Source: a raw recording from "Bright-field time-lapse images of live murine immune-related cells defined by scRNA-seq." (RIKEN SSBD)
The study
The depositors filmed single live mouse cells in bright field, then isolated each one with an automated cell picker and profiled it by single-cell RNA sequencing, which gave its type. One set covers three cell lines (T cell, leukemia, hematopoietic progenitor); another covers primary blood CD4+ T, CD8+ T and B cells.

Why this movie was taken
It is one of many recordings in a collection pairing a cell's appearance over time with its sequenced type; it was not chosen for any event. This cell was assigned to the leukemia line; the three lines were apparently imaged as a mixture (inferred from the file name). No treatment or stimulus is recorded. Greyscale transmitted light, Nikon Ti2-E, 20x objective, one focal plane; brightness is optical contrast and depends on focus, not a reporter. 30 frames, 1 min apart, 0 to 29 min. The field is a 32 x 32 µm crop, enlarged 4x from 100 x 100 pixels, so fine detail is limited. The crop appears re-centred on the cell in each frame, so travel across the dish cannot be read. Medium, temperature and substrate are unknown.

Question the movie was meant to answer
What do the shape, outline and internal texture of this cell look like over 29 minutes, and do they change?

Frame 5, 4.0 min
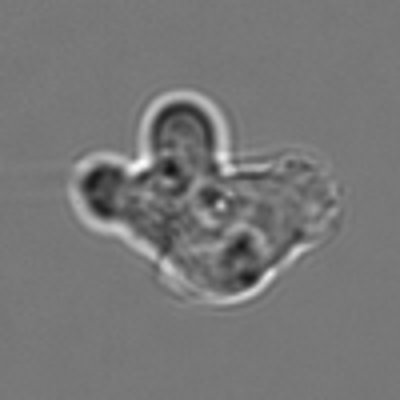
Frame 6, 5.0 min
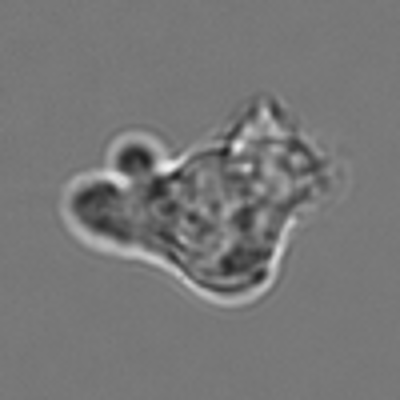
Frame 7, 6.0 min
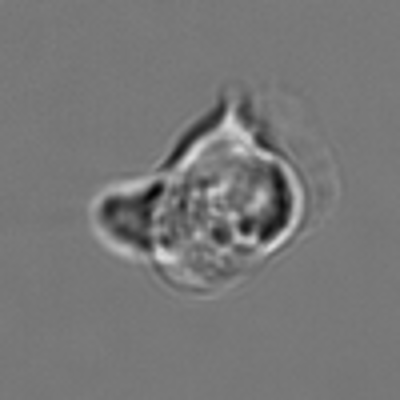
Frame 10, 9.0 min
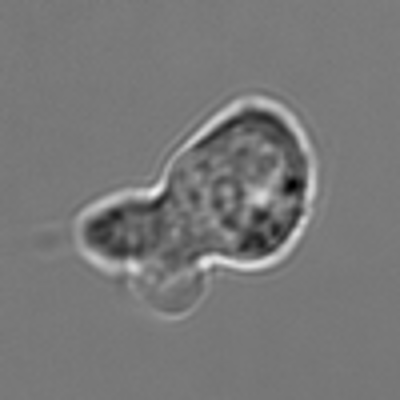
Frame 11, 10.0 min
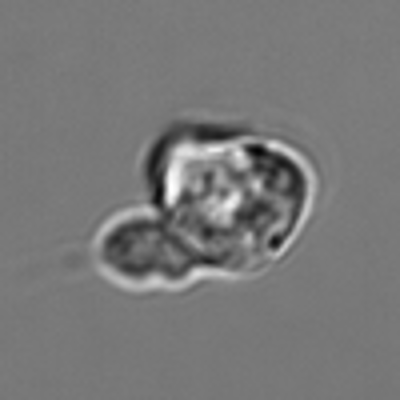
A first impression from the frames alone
A lasting side-to-side asymmetry: dark organelles stay on one distal flank while most fronts form on the other. Seen: with the knob as rear, most fronts from 4 min on form at the tip or on one flank (peak at 6, shoulder, flap and cone at 10-12, dome at 17, pseudopod at 23, lobe at 25-26, pouch at 27 min). The darkest granules repeatedly gather on the opposite distal flank (about 4-9, 14-16, 18-19, 21-22 and 25-29 min). Exceptions: the 2-3 min sheet and the second corners at 19-20 and 27 min lie on the organelle side, and a dark spot sits near the protruding flank at 11-13 min. The notes treat texture as scattered and reshuffled and describe only a front-rear axis. Inference: a second, transverse polarity may exist, with the nucleus or organelle cluster (perhaps with the centrosome) stiffening or starving one flank of protrusion. Alternatives: the cell lies tilted, or the organelles are simply excluded from whichever side is thin.

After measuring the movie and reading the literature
Dark granules favour one flank; protrusions ignore them
In one crawling mouse leukemia cell the dark granules lay on the same side of the body in 26 of 30 frames, but new protrusions did not reliably form on the opposite side, so nothing here shows that the granules hold protrusion back.

The proposed link fails its main test. If dark granules or the nucleus held protrusion back on one flank, new fronts should arise on the other. After 4 min, 13-15 of 21-28 new lateral protrusions did so, no more than chance allows, and 14-16 of 24-31 arose opposite the granules of the frame before. Gained area is not significantly one-sided, and granule offset and protruded area do not oppose each other over time (r = +0.04 to +0.21; 83% power for r = -0.5). No dye or z-stack exists, so the mechanism is untested, and a weak or slow link remains possible.

The granule half holds in this one cell. It has a lasting rear knob and fronts that change every minute. In a central disc that the outline cannot skew, darkness lies on the image-lower flank in 26 of 30 frames, about 0.7 um off axis. This survives changes of axis, filter and resolution. The smallest disc gives 22 of 30, a strict block test p = 0.06, and the circle centre as reference weakens it. The granules are not distal on average, and bright granules show no side.

Some evidence favours the reader. The upper flank carries more standing area in 18-19 of 26 frames, though the block test over all frames gives p = 0.065. Seven of the ten most lopsided frames are opposite to the granules, five of them in one late run. The early sheet, which the reader called an exception, in fact lies opposite the granules measured then. Frames 5, 17 and 18 go the other way.

Optics contribute. The halo is brighter on the granule flank and tracks granule offset in larger discs, as a thicker or tilted flank would give, but less in the smallest disc. A fixed shading direction cannot be excluded from this movie, whose axis hardly turns; other movies speak against it, since their offsets point elsewhere and a progenitor cell on the same plate has none.

Two other knobbed leukemia cells show weaker offsets to the same hand (20/26 and 19/25 frames), nearer the knob and not significant in block tests. Three of three is a one-in-four chance, so this is only a lead.

The record says nothing on this and no paper was found. The nearest opened paper shows side-biased organelles in patterned myoblasts, on the more active side. What is left is an unlabelled example in one crawling leukemia cell: a stable off-axis granule cluster, perhaps on a thicker flank, with no demonstrated effect on protrusion.

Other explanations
1. Thicker or tilted lower flank making interior and halo contrast stronger. For: flank halo brighter on the granule flank in 22-23 of 30 frames; it follows granule offset at r = 0.53-0.68 in larger discs. Against: r = 0.22 in the smallest disc; discrete granules are visible; low-pass shade bias p = 0.64 over all frames, 0.03 for f5-30. No z-stack, so it cannot be settled. About 20% as main cause.
2. Fixed optical shading. In the main movie alone it cannot be excluded: the axis barely rotates (resultant 0.98) and shuffling axes leaves the offset unchanged, P = 0.86. Against: the granule offset points down here, up and right in plate3_85, up (p = 0.002) and weakly left in plate7_12, and nowhere in plate4_53 from the same plate, whose halo is brighter on the right while this cell's is brighter on the left. About 5%.
3. Geometric coupling of outline and axis: controlled by a symmetric disc and the thread axis. It may inflate the positive correlations in a check.
4. Transverse polarity, granules or nucleus restraining protrusion: predicts opposition over time, not found. About 5%.
5. Chance and selection by eye: serious for protrusion side; about 5% for granule side.

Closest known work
Nearest: PMC10942803 (opened, passages). Mouse myoblasts on micropatterns: Golgi, lysosomes and mitochondria lie mainly on one side of the nucleus-centrosome axis, reversed by latrunculin A. Same: organelles on one side of a front-rear axis. Differs: labelled, hundreds of adherent patterned cells; organelle side linked with more activity, opposite to the reader's idea. Left as new: only an unlabelled example in a crawling leukemia cell.
PMC8184920 (opened, passages): lysosomes in body and uropod of polarized dendritic cells, promoting myosin II contraction; front-rear, not lateral.
PMC12307229 (opened, passages): order of nucleus, centrosome and organelles in migrating leukocytes; axial, not lateral.
PMC6527183 (not opened, abstract): lateral offset of endothelial cell centroid from the nucleus-centrosome axis.
PMC2668753, PMC7465517 (not opened, abstracts): pseudopod placement is ordered, with memory, so clustering needs no organelle cause.

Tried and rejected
Tried: knob-circle, thread, horizontal and fixed axes (the f5-30 counts for the fixed axis were cut off in the output and are not used); percentile and band-passed spots; discs of several sizes; native resolution; standing area, gained area and event counts under three registrations; same-frame and one-frame lag; circular-shift, axis-shuffle, random-rotation and block nulls.
Artefacts: re-centring of the crop cannot make the granule bias, which is measured relative to the cell; it does affect gained area, hence three registrations, and circle registration gave the strongest bias (p = 0.09) with a same-side correlation of +0.51. The 4x enlargement is not the cause (26/30 at native size). A single focal plane could produce part of it through thickness or tilt. One-minute sampling can merge or miss short protrusions.
Not supported: bright granules have no side bias (17/30, p = 0.3); halo does not oppose protrusion (r = -0.02). The thread is faint in many frames, so its axis was interpolated.
Could not be run: nuclear or centrosome label, z-stack, more cells.

